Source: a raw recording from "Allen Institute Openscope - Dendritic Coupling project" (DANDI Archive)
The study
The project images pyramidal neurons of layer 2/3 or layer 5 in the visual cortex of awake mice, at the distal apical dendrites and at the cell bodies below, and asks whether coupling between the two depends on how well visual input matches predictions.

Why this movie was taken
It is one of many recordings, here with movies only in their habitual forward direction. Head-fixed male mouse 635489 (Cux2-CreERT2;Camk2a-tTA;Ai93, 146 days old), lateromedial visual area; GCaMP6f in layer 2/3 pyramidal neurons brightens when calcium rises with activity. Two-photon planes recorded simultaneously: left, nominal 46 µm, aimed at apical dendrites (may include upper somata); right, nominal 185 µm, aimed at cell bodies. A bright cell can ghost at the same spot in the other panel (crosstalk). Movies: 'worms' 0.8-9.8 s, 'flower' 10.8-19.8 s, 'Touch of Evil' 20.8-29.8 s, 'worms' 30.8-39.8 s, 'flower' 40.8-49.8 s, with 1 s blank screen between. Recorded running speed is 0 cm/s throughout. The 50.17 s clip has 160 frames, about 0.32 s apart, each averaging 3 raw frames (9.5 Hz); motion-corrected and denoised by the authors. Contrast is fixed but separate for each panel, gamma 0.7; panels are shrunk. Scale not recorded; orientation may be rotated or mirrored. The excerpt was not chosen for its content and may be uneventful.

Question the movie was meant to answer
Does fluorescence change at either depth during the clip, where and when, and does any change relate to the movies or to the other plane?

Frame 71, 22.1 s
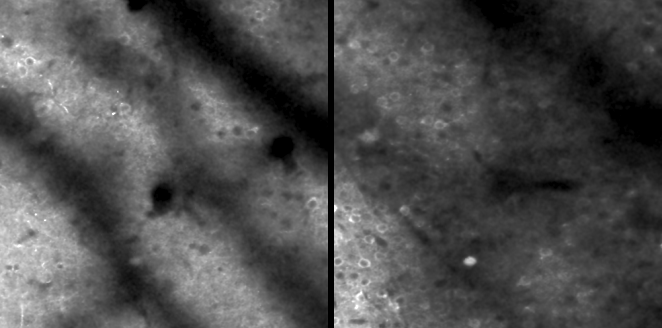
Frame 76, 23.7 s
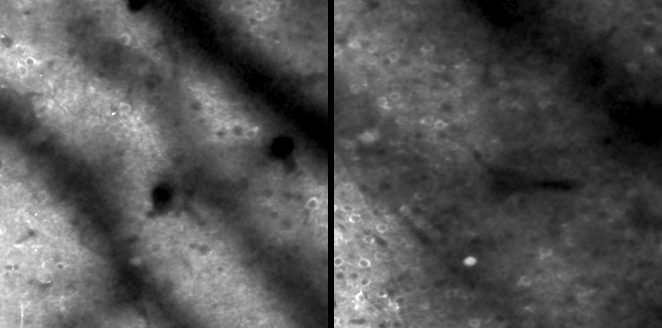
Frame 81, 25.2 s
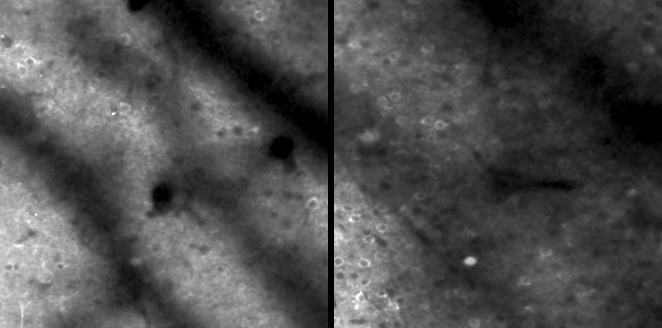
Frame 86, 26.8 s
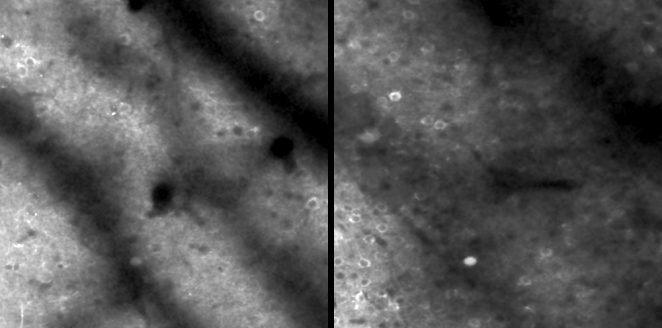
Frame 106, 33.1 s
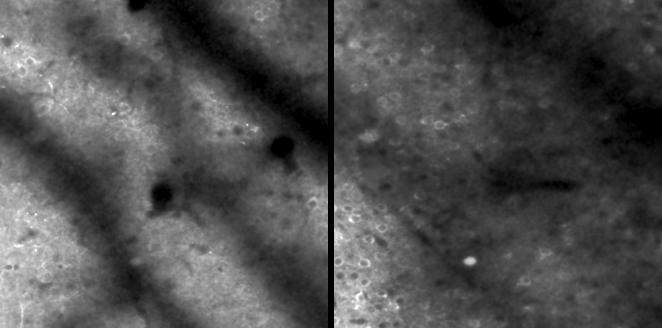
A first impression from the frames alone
A deep cell at the field margin is bright soon after three successive movie onsets. Seen in the close-ups: this cell is not bright at 19.9, 30.0 or 40.1 s, but is bright at 21.5-22.1, 31.2 and 41.3 s. That is 0.4-1.3 s after the onsets of 'Touch of Evil', the second 'worms' and the second 'flower'. It is still fairly bright at 32.8 and 42.9 s, and bright again at 46.1 s without an onset. The notes did not follow it, and the summary says that no cell repeated reliably. Inference: it may respond to the blank-to-movie transition (luminance or contrast step, or surprise) rather than to one film. It was not evident at 1.3 or 11.4 s. That counts against strict reliability, unless the cell was out of focus then. Only selected frames were compared and the cell is cut off, so this is a candidate.

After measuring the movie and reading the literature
Edge cell's flashes mostly begin before movies start
A half-visible brain cell that seemed to light up just after three movies began had, in two of the three cases, already brightened during the blank screen before the movie, and the next day what looks like the same cell ignored most movie starts, so it is not a reliable start-of-movie detector.

The test that would settle this, aligning the cell to every film start and end in the session with a verified stimulus clock, could not be run. The clip holds five onsets and four full blanks, a small excerpt of the recording.

The first reader noticed a cell body cut by the left edge of the deep plane that was bright shortly after three consecutive films began, and suggested that it answers the blank-to-film transition. I followed it through all 160 frames.

The cell and its brightenings are real. It is silent for 21 s, then shows four transients, at 21.5-22.7, 30.3-32.8, 40.4-43.5 and 45.8-47.0 s, peaking 13-22 robust SD above its quiet level. Tissue does not slide into view: residual motion is below 0.1 pixel, and difference maps show a soma-shaped patch alone. A weaker copy in the shallow panel is probably ghosting from the deep plane (inference; r=0.88), though it is stronger and less even than for other cells.

The timing claim fails. The selected stills jumped from 30.0 to 31.2 s and from 40.1 to 41.3 s. In between, the cell had already risen, at 30.3 and 40.4 s, about half a second before the films at 30.8 and 40.8 s, while the screen was blank. Thus 2 of 3 supposed onset responses precede onset. Averaging limits timing to 0.3 s, and denoiser smearing is unlikely, because the 21.5 s event rises in one frame without a precursor. The first showings of 'worms' and 'flower' evoked nothing.

Could it answer the end of a film? Two of four full blanks contain a rise, and an uncorrected shift test gives p about 0.03. But the cell was picked from many: against 88 regions the corrected p is 0.33 for offset and 0.82 for onset, and the number of regions passing p<=0.05 is what chance predicts. Next day, what appears to be the same cell (matched by neighbours, inferred) fired near 1 of 5 onsets, twice in mid-film, and in 0 of 4 blanks.

What is seen is four transients of one cell. Their cause is untested. My reading, about 70% likely, is sparse activity whose fit to the film schedule is mostly coincidence and selection. An unreliable offset or blank response remains possible, about 20%. It would be familiar: an earlier OpenScope dataset shows population transients at both stimulus onset and offset (PMC10192216), and layer 2/3 cells rising in the grey between stimuli are described in PMC13496207. I found no paper on this dandiset, and the record reports nothing on this cell. Nothing new is established.

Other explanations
1. Unreliable film-offset or blank-screen response (about 0.2). FOR: 2 of 4 full blanks contain a start, 0.5-0.6 s after films ended; rise per offset 0.7, 7.0, 13.0, 13.2 SD. AGAINST: nothing at 9.8 s; the 21.46 s rise is 1.66 s after an offset; 0 of 4 blanks above 5 SD next day (one slow rise reaches 3.8 SD); family-wise p=0.33.
2. Anticipation of the next film (about 0.02). FOR: starts before onset. AGAINST: abrupt rise without ramp; missing at 2 of 5 onsets. Predictability of film timing to the mouse was not tested.
3. Response to film onset, contrast step or surprise, the first reader's inference (about 0.04). FOR: the 21.46 s event, and one next-day event about 1 s after an onset. AGAINST: pre-onset starts, missed onsets. A stimulus clock recorded late by 0.5 s or more would rescue 2-3 of the 4 starts; the clock could not be checked.
4. Sliding or focus artefact at the margin (about 0.02). FOR: r=0.54 with a 0.02 px shift. AGAINST: the shift is tiny and neighbours are flat.
5. Source in the shallow plane, ghosting into the deep one (about 0.02). FOR: shallow copy r=0.88, slope 0.34, above the 0.10-0.27 of 11 other bright deep spots, and uneven between events. AGAINST: the copy is weaker and soma-shaped. Saturation or denoising as the cause of the unevenness was not tested.

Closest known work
Nearest, PMC10192216 (opened, passages): two-photon somata and apical dendrites, earlier OpenScope dataset. Same: mean fluorescence shows distinct transients at grey-to-stimulus onset and stimulus-to-grey offset. Differs: Gabors and visual flow, population means, not natural films or one cell. What is left as new: nothing established.
PMC13496207 (opened, passages): layer 2/3 cells in area PM and PPC; a stimulus-inhibited class rises in the grey before the next stimulus, argued not to be predictive. Differs: 0.2 s audiovisual stimuli, gradual ramps over many trials; here abrupt and on 2 of 4 blanks.
PMC10849505 (opened, passages): layer 2/3 V1, temporally specific activity in the grey between grating sequences. Differs: V1, gratings, population.
PMC10860604 (opened, passages): pattern-violation responses; no natural-film offset result in those passages.
PMC8397750 (not opened, abstract): V1 responses to repeated natural films are sparse episodes with unstable gain across weeks. Differs: V1 and weeks.

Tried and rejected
Sliding and focus change at the margin. Light leak. Denoiser smearing as cause of early starts. Population onset or offset volley: no window convincingly exceeded circular shifts in either plane of four natural-film movies; the automatic detector found this cell's three near-onset events independently but did not list the 45.75 s burst, so its counts are incomplete. Coupling to overall brightness is weak (r=0.22 panel, 0.14 patch). Neighbouring edge cell at y 261: rises with the 40.4 s event, below 0.10 at 20.8 and 30.8 s.
Needed but not possible: full-session alignment, pupil/arousal, unsaturated raw data, stimulus clock check.

